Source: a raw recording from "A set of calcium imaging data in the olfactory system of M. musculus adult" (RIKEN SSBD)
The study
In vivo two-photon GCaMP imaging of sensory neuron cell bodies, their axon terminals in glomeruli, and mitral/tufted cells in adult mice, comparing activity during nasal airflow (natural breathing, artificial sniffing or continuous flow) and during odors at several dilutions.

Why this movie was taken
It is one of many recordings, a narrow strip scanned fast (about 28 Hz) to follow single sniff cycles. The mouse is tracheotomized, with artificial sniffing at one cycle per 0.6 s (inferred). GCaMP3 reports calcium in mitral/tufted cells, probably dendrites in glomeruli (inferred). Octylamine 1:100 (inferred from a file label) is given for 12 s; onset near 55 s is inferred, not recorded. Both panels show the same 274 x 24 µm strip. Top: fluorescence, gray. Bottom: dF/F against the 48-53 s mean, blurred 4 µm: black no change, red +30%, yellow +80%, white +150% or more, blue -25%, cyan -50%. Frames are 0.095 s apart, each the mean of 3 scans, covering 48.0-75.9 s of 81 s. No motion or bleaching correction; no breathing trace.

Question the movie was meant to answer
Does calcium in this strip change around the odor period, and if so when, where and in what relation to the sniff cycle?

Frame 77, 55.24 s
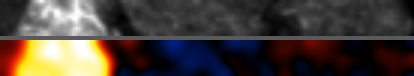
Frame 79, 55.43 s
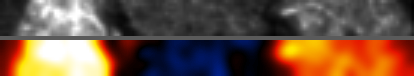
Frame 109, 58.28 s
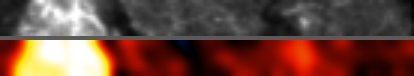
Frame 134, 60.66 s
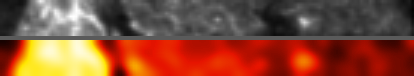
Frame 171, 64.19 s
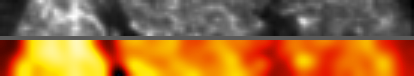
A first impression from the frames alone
The third territory responds twice with different dendrites leading each time: gap-side branches in the early transient, the far flank and compact spot in the late build-up. Seen: at 55.43-55.90 s calcium is highest in the process beside the gap and its branches. The far flank fades first and is near baseline at 59.14 s. By 66.28-67.04 s the hottest point is a discrete site in the far flank, and a less active wedge persists between it and the compact spot. Established: sister mitral/tufted dendrites share receptor input, so one uniform drive should scale one fixed pattern. Inference: early- and late-responding cell classes (for example tufted and mitral), two abutting glomeruli, or inhibition that differs between branches could change the pattern. Slow focus drift could also change it in part, since the tissue was not motion-corrected.

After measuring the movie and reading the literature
One glomerulus-sized patch, three time courses
In one mouse smelling octylamine, one glomerulus-sized patch of smell-circuit dendrites lights up twice, and in all four recordings of that patch its two sides and one bright spot keep their own timing.

Not tested, and not testable in these files: which cells these are, where the glomerular borders lie, and what causes the difference. All counts are four trials of one territory in one mouse with one odor.

The strip crosses three bright territories that look like glomeruli filled with mitral/tufted dendrites (inferred). The third responds about 0.4 s after the first, fades, builds up again and stays high after the inferred odor end. The first reader claimed that different parts lead each time. In 4 of 4 trials they do. The process beside the gap leads the far flank early, by only 6-13% in absolute signal. The far flank collapses faster, so the process exceeds it 2.7- to 5.6-fold at 3-4 s; later the ratio is 0.50-0.67.

The claim needs narrowing. During the odor most pixels (288 of 410) stay below their early level in every trial, and only 30 exceed it, mostly in the spot and the dim corner. The far flank passes its early level in 3 of 4 trials. Only after the odor is the crossover widespread and complete: far flank above, process below, 4 of 4. That last comparison, not the ratio, excludes one drive read through a static non-linear indicator. The spot is sustained rather than part of a second wave.

Could the display or processing have made this? Not frame averaging (0.095 s against changes lasting seconds), and not the choice of excerpt, since four trials agree. Light smoothing in the file could help zones look contiguous, but the same clustering fails in territories 1 and 2. Territory 1 keeps its map (noise-corrected 0.96 against 0.65), simulated shifts do not reproduce the change, and subtracting gap haze strengthens it. Local axial movement remains untested.

Two readings survive almost equally. Sister cells with partly segregated tufts may share input: common onset, equal late sniff phase, trial fluctuations that covary even when aligned on territory 1 (0.74 late, against 0.10 with territory 2). Or two similarly tuned glomeruli may touch: the change is regional, and the gap-side part rebuilds later (7.1-8.7 s against 7.0 s). The border measure is ambiguous.

The source paper was not found, so whether it shows this is unknown. The nearest paper opened, PMC6597857, already shows different timing among sister tufted cells of one glomerulus; PMC5890244 does so for spikes. What may be new is only the spatial map over seconds in one territory, provided it is one glomerulus. A sensory-axon label or z-stack would decide.

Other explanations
1. Two abutting glomeruli with similar tuning, 0.4. For: contiguous zones, regional rather than branch-level change, different late half-rise. Against: no dark gap as around territories 1-2, same onset, same late sniff phase, covarying residuals, parts only about 30-50 um wide (small by general knowledge). Not decidable here.

2. Focus drift or motion, 0.03. For: no correction; late shift 0.2-0.4 px. Against: territory 1 keeps its map in the same frames; a 1 px x shift of the early map still gives 0.91-0.93; no shift raises early-late above 0.59-0.73; time-locked in 4 of 4 trials. Local axial movement cannot be tested without a structural channel.

3. Indicator non-linearity, 0.05 as the main cause. Correction to my first draft: reversal of the process/far ratio alone does not exclude it, because each pixel could have its own monotonic transfer. The decisive comparison is early against post: the process falls (0.39-0.44 to 0.26-0.29) while the far flank rises (0.35-0.42 to 0.49-0.51) in 4 of 4 trials, which no set of static monotonic transfers of one drive can give. Early against late alone does not show this cleanly (3 of 4). Different calcium kinetics between compartments remain possible.

4. Out-of-focus light, 0.05 for the main effect. For: gap dF/F reaches 1.2-1.5 late; the spot regresses on territory 2 with weight 0.86-0.99. Against: subtracting the gap signal strengthens the reversal (late 0.35-0.58, early unchanged at 1.06-1.13).

5. The spot is a separate cell or a dendrite of territory 2, 0.5. For: sustained, sniff phase between territory 2 and the rest, regression above. Against membership in territory 2: its mid level is steady (0.18-0.21) while territory 2 varies 0.04-0.11; residual correlation -0.55 and -0.39. The reversal does not need it.

6. Mitral versus tufted as the cause: cannot tell; no depth or marker, and late sniff phases agree.

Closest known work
Nearest: PMC6597857 (passages opened), Short & Wachowiak 2019. Same: artificial inhalation, two-photon; sister superficial tufted cells of one glomerulus differ in onset latency, time to peak and duration. Differs: cell bodies and averaged single inhalations. Left as new: a repeatable map of opposite slow weighting across the dendrites of one territory over seconds and after the odor, if it is one glomerulus.

PMC5890244 (passages opened): sister M72 mitral/tufted cells have diverse timing to most ligands. Differs: spikes in awake mice, first sniff, no map.

PMC8059884 (passages opened): transient, facilitating and biphasic glutamate drive onto MT tufts, closely matching MT calcium. Explains a biphasic whole-glomerulus signal; no within-glomerulus split in the passages read.

PMC3578271 (passages opened): ON, OFF and inhibited juxtaglomerular cells near their glomerulus; relevant to spot and after-response.

PMC7485133 (passages opened): review; nothing matching in the passages read.

PMC6397951 and PMC6175855 (abstracts only): homogeneous input among juxtaglomerular cells of a glomerulus; neuropil follows input while fewer interneurons and mitral cells respond.

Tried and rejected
- Single scaled pattern: rejected.
- Drift, clipping, duplicate frames, haze.
- Spot or dim gap corner as sole cause: masked, noise-corrected early-late is 0.62.
- Clustering as a product of smoothing or of the method: fails in territories 1 and 2.
- Covariation as an alignment product: survives alignment on territory 1. Aligned by the clock, territory 1 covaries too early on (0.91), so shared odor-arrival jitter is present there.
- My first argument from ratio reversal against saturation: withdrawn and replaced.
- Sharp border: undecided. Late/early index: step R2 0.43, line 0.27, cubic 0.57; decay fraction: step 0.50, line 0.53.
- Different sniff phase of the two parts: not found late on; too weak to use at 57-60 s.
- Branch-by-branch patchwork: not supported.

